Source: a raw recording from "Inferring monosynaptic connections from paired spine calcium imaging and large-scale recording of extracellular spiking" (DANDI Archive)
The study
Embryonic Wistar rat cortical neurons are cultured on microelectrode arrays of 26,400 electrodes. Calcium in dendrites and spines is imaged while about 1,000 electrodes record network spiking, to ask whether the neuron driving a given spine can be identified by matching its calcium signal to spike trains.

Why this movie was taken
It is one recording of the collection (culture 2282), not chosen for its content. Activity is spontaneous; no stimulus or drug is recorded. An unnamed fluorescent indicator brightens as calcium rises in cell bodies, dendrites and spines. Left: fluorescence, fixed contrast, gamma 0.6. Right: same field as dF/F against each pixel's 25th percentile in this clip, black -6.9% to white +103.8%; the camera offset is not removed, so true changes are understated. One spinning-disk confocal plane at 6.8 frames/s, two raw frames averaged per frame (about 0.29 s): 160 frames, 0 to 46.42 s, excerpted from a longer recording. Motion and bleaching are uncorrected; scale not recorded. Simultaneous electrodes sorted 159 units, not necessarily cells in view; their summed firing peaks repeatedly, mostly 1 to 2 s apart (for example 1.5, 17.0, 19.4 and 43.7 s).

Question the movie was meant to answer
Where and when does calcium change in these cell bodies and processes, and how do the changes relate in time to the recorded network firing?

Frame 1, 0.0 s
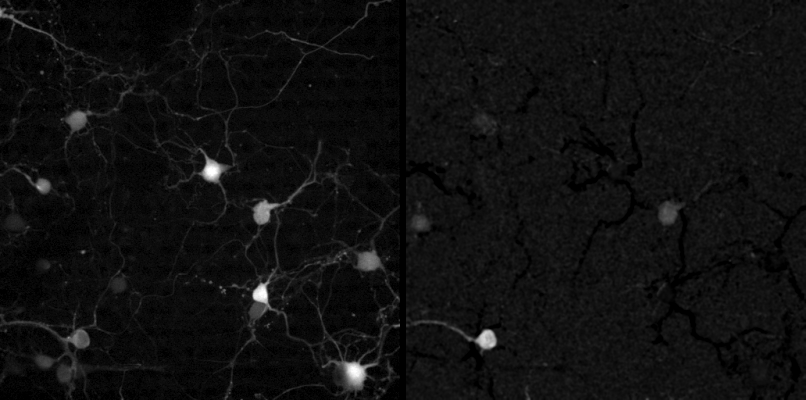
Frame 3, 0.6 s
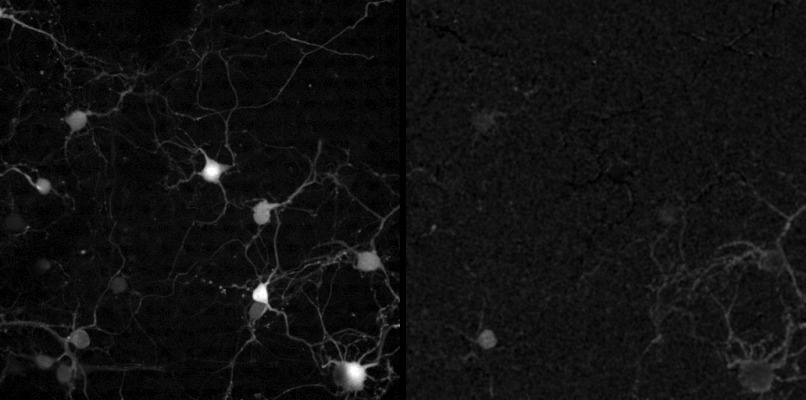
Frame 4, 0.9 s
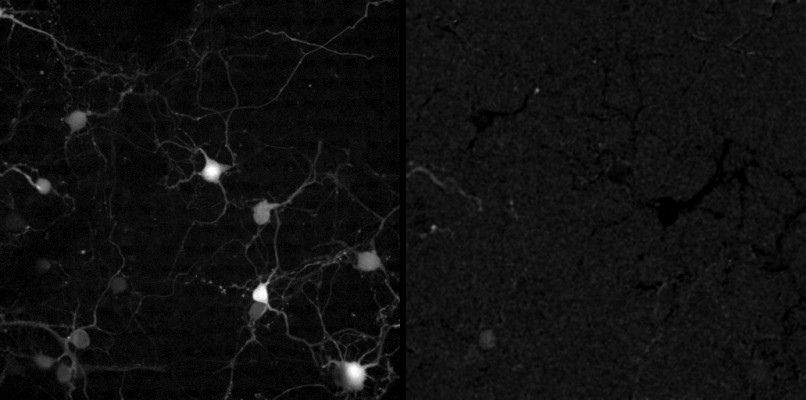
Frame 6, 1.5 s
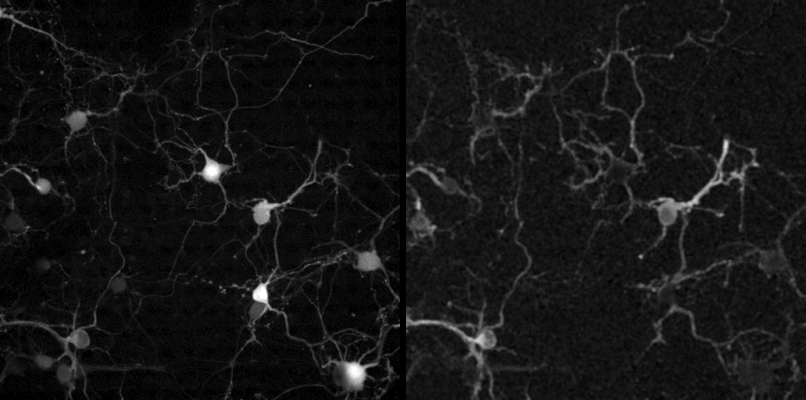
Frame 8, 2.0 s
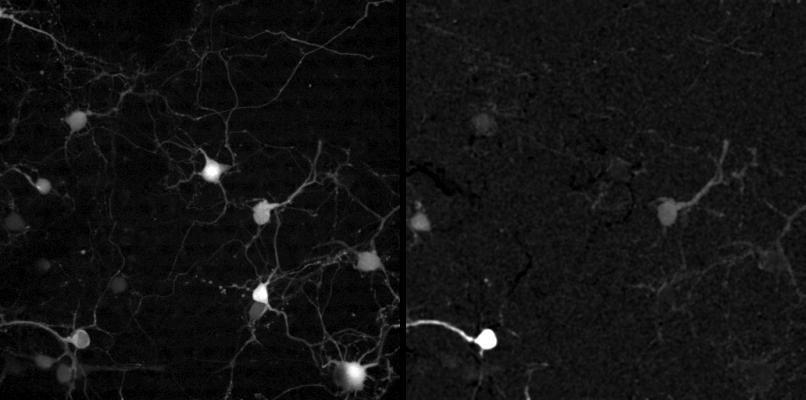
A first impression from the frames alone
One neuron's burst responses shorten, weaken, stop for about 8 s and then return at once near full size, while the network keeps bursting. The kymograph shows somatic transients lasting over 1 s in the first 9 s. They become briefer and then weaker through 26 s, and the soma sits below baseline for most of about 30.7 to 39 s. At 39.4 to 39.7 s it doubles again. There was an earlier single lapse: a weak response at 10.5 s, a dark soma to 12.6 s, then full recovery. Progressive shortening followed by abrupt return suggests a slow, reversible gate on this cell's output, such as a slow potassium current, sodium channel inactivation, a shift in inhibition or depression of its inputs. Bleaching or death would not recover. My notes read the small rise of the thick process at 35.6 and 37.7 s as input without output, but an overlapping second neuron also brightens there and could supply that signal.

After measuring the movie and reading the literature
Neuron's burst response collapses with a neighbour's, then returns
Over half a minute one cultured rat neuron's calcium responses to network bursts shrank to almost nothing and then jumped back, and one clearly separate nearby neuron weakened less strongly in the same bursts, so the change was not private to one cell, though its cause was not tested.

What could not be tested comes first. Deciding why this neuron fell away needs its spike train, block of its inputs or a patch recording, and none was available; whether bursts began elsewhere could not be timed at 0.29 s per frame. The cause is therefore inference.

What is seen, in 1 neuron over 22 bursts, is a real loss and return. Its calcium jump falls from about 2,900-3,200 units in the first bursts to about 1,500 near 25 s and 138-474 in 4 bursts at 31.6-37.4 s, then reaches 2,254 at 39.4 s. An earlier lapse at 10.4 s (409) heals by 12.6 s, and 41.5 s is weak again. Neighbouring structures do not move. A rise in local edge sharpness probably reflects the soma dimming, but leaves a small doubt.

The shortening is mostly the ratio panel clipping in 14 early frames; decay at matched calcium has no trend, though early peaks are flatter. The dark soma is rest, not suppression, because the baseline contains residual calcium. Two of the 4 weakest bursts still give a small transient.

The failure is not private. One clearly separate neuron 134 pixels away falls to 0.66 in the same 8 bursts (p=4e-5) and still follows the focal cell after time and network count are removed (partial r 0.85). In all, 4 of 5 somata within 150 pixels weaken significantly, but neurites cross or adjoin three of these, so the safe count is 1 of 1. Of 8 farther somata, none has partial r above 0.3. The picture is not tidy: the centre cell also weakens (0.70) without recovering at 39.4 s, a left cell strengthens (1.46), and at 10.4 s three distant cells dip too. Among weak bursts alone the two cells' correlation is not significant.

I put a shared change in drive at 60% and an intrinsic gate as main cause at 25%; the focal cell's much steeper fall keeps the gate alive.

Averaging two raw frames lowers peaks about equally throughout and cannot create the run. A single plane can mix overlapping branches, and does affect who owns the process. The clip is 320 of 1,800 raw frames, so whether such runs recur, or are this cell's norm, is unknown.

No run of 3 appeared in 28 somata of five other movies, about three of them sensitive; correlated burst-to-burst variation is common there (19 of 34 pairs). Yada 2016 (PMC4815764) already describes runs of similar bursts recruiting different sub-populations, and PMC4077315 near-stop and recovery in single neurons. What is left is one calcium example: ordinary in kind.

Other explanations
(a) Cell-intrinsic slow gate as main cause, about 25%. For: the loss is far larger here than in the neighbour (0.15 vs about 0.6; log-log slope 3.4), and the neighbour barely steps up at recovery. Against: the separate neighbour follows it burst by burst, also outside 27-38 s (rho 0.83, n=16); no detected dependence on preceding interval (rho 0.31, p=0.17) or previous amplitude (0.13, p=0.56), weak tests at n=21. Input and gate may combine.
(b) The focal cell drives the neighbour: about 10%, untestable here.
(c) Drift, focus, bleaching, death: <5%. Neighbouring crops are still, blank background flat and the response recovers; the local sharpness rise leaves a small doubt.
(d) 'Input without output' in the thick process. Silent-burst images show the process and branches lit with a faint soma. I see no second soma at the junction, so these may be the cell's own dendrites; NMF separates their time course, which fits either two cells or faster decay in thin branches. Undecided.
(e) Optical crosstalk: unlikely for (14,222), which has its own sharp structure and keeps larger events while the focal soma is dark; possible for the three crossed somata.

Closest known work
Nearest, PMC4815764 (Yada 2016; opened in part). Same: dissociated rat cortical cultures; bursts recruit differing sub-populations, similar bursts come in consecutive runs with abrupt class transitions, attributed to hidden network states; small and large bursts coexist. Differs: electrical, unsorted, no calcium and no single-cell amplitude. Left as new: only a single-neuron calcium example with a steeper fall than one neighbour's.
PMC4077315 (opened in passages). Same: single cortical neurons driven synaptically fail, nearly stop and fully recover; synaptic dynamics dominate at low rates. Differs: imposed stimulation, network activity suppressed, no neighbour comparison, sessions of minutes.
PMC3795681 (not opened; abstract): adaptive mechanisms shape burst intervals with inhibition blocked.
PMC13583218 (not opened; abstract): heterogeneous recruitment in human slice cultures.

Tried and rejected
Drift and focus: shift near zero in neighbouring crops. Duplicate consecutive frames: none. NMF: does not assign the branches to a second cell. Onset order between regions: unusable at 0.29 s per frame. Width as shortening: rejected, matched-level decay has no trend. History dependence: not detected. Thin neurite at (122,210): amplitude at the noise floor. First version's claim that cells elsewhere are unchanged and the effect is confined to the corner: withdrawn. Distance profile of active patches: kept only as support, since patches belong to a few cells.

